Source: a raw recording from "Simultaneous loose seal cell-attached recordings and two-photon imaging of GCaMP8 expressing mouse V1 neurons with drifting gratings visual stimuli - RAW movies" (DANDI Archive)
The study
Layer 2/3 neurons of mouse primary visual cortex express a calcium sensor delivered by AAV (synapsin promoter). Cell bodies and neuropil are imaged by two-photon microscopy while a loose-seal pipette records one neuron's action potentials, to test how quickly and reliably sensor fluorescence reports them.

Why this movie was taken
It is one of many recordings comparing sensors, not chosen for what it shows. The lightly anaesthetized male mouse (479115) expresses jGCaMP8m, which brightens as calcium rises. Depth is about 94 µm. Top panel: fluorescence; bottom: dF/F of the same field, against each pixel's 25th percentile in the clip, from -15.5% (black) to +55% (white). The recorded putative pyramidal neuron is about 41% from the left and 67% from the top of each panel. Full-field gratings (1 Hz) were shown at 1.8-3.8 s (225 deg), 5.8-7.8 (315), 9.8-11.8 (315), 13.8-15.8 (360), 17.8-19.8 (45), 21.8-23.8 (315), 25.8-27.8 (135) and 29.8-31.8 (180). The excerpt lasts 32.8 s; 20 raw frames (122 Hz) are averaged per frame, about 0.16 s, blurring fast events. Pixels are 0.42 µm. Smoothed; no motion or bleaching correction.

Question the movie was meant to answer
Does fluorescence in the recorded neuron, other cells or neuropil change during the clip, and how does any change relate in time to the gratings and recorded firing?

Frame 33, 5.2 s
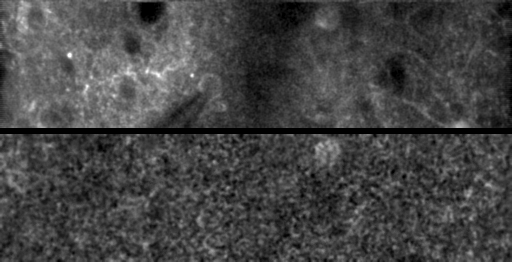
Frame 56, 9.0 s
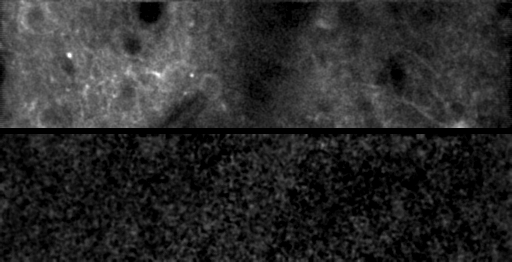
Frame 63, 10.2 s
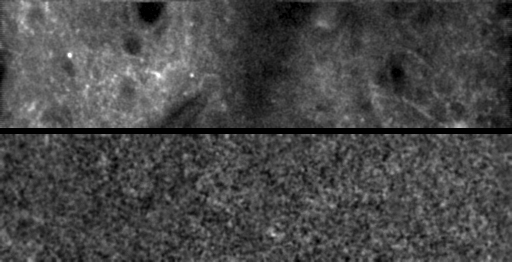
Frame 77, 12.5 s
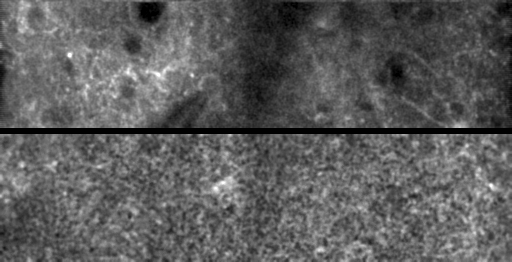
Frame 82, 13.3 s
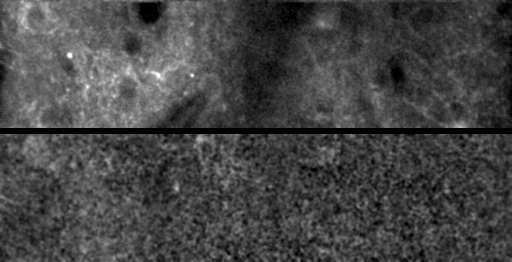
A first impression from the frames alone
One fine structure seems to be raised late in gratings of several directions, while the neuropil adapts. Seen: a spot in what looks like the same place is raised at 2.8 and 3.6 s (225°), 7.4 s (first 315°), 18.7 and 19.7 s (45°), 22.5 s (third 315°) and 27.1 s (135°). It is also raised just after offset at 15.9 and 28.0 s. It is not evident at 4.6, 5.2, 9.0, 20.8, 21.5, 24.9, 25.3, 29.4 or 32.8 s. The notes mention it twice (18.2-20.0 s and up to 27.9 s) but never link the events. Neuropil usually fades before offset, whereas this spot is often present late and for about 0.2 s after offset. Established: inhibitory interneurons and some thalamic axons in mouse V1 are broadly tuned, and some inputs are sustained. Inference: it could be a bouton or dendritic piece carrying a sustained, weakly selective visual signal. It was judged by eye in selected frames and was not obvious in the second 315° grating.

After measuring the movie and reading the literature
A tiny neurite responds to every grating shown
A roughly 3-by-5-micrometre spot in mouse visual cortex brightened during all 8 gratings shown (6 movement directions, one movie), usually being brighter late than early in each; it is the strongest of 41 such spots in the field, and which cell it belongs to is unknown.

What could not be tested comes first. No other movie of this cell, no 122 Hz data and no axial motion signal were available, and directions 90 and 270 deg were not shown. Cell type and mechanism are therefore inference, and everything about this spot rests on one place in one movie with eight gratings.

The first reader linked faint spots at the top edge of the field. The link holds: the patch sits in the same place each time it appears, about 3 um wide and 4-5 um long. It is raised in 8 of 8 gratings without neuropil subtraction, including three (second 315, 360, 180 deg) the reader did not list as raised during the grating. Searching the whole field under jittered onsets never produced so consistent a place (0.143 against a null maximum of 0.066, 500 draws).

The 'late' part is real but weaker. After ring subtraction the spot is brighter late than early in 8 of 8 gratings. In the raw trace it is 8 of 8 or 6 of 8, depending on the early window. The ring itself fades in only 5-6 of 8. The fading surround thus exaggerates the climb. After offset the signal falls in 8 of 8, though barely in two raw 315 deg trials where the surround rises; a tail of a few tenths of a second needs only visual latency and decay (inference).

Could processing have made it? Averaging 20 frames blurs time by 0.16 s and smoothing widens the spot, but neither makes a stimulus-locked response; the per-pixel baseline and dF/F scaling are constant in time. The clip is an excerpt, so the eight trials may not represent the session. Motion was uncorrected: in-plane shifts are tiny and not stimulus-locked, yet regressing them out halves the on-off contrast and local vertical shift correlates at -0.38, so a small motion part cannot be ruled out.

The spot is not unique. Forty-one puncta here rise in 8 of 8 gratings; similar numbers appear in two of five other movies, both jGCaMP8m from one mouse. Only 3 of 41 also climb in at least 7 of 8. 'Unselective' is only weakly supported, as 315 deg gave about half the response of 135 deg.

A broadly tuned, probably inhibitory, neurite or several overlapping neurites fit best. Correlated fluctuations with the other two climbers hint at one cell, but random places match as well. The passages read in the source paper treat cell bodies and do not report this. The nearest paper, PMC8873261, already shows V1 cells, including PV and VIP cells, growing during gratings in awake mice. What is left is a modest new case of a known kind.

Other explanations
1) Several overlapping axons or dendrites with different preferences, or a pyramidal dendrite (about 35%): not excluded at 0.42 um pixels with smoothing; neuropil is reliably driven. 
2) Thalamic bouton (about 8%): virus was put in V1, and the extent is large for one bouton (inference). 
3) Late shape made by subtracting fading neuropil: true for part of it. The raw climb is smaller (0.06 vs 0.10) and 6 of 8 in strict windows. 
4) Axial displacement (about 4%): no axial data, so not directly testable; static bright puncta average -0.001 (though 5 of 25 had a consistent sign: 2 up, 3 down) and in-plane motion is absent. 
5) Haemodynamics or light leak (about 2%): the signal is punctate and drops quickly. 
6) Recorded neuron's own neurite (under 1%): it fired only at 24.4 s, when the spot was low.

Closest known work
Nearest: PMC8873261 (passages opened). V1 neurons during 10 s, 1 Hz drifting gratings; a subset of pyramidal cells, and PV and VIP cells, sensitise while others depress. Same: response growing beside fading neighbours. Differs: somata, GCaMP6f, awake, preferred direction. 
PMC10963032 (passages opened): chandelier cells are visually driven and weakly orientation-tuned. Differs: identified somata, awake. 
PMC5519560 (passages opened): grating-driven neuropil patches in lightly anaesthetised V1, coherent to 200 um. Differs: patches, not puncta. 
PMC8918919 (passages opened): tuning of lateral posterior thalamic boutons in V1. Differs: identified axons, 2 Hz. 
PMC4460767 (abstract only): broadly tuned VIP cells. 
Left as new: only that one unidentified punctum shows breadth and late growth together in a lightly anaesthetised mouse.

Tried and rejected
Whole-trace circular shift: came out 54 of 201, uninformative because the 4 s stimulus is periodic and the response delayed; replaced by per-trial jitter and a field-wide null. In-plane shifts regressed out: the on-off contrast fell from 0.083 to 0.045, and the spot correlates -0.38 with local dy; those shifts are below 0.1 px with no on/off difference, but this counts against a perfectly clean result. Phase-shift control of the puncta count: 41 at true onset, 0 at a 1 s shift, but 13-16 at 2-2.25 s, where gap-active contrast would show, and 40-42 negative there, as expected for the inverse. 1 Hz modulation in 315 deg: phases -92, -46, -79 deg, only a hint. Late climb as a general feature of puncta: rejected, 3 of 41, median difference -0.003. Not run for lack of data: 122 Hz traces, other movies of this cell, axial motion.

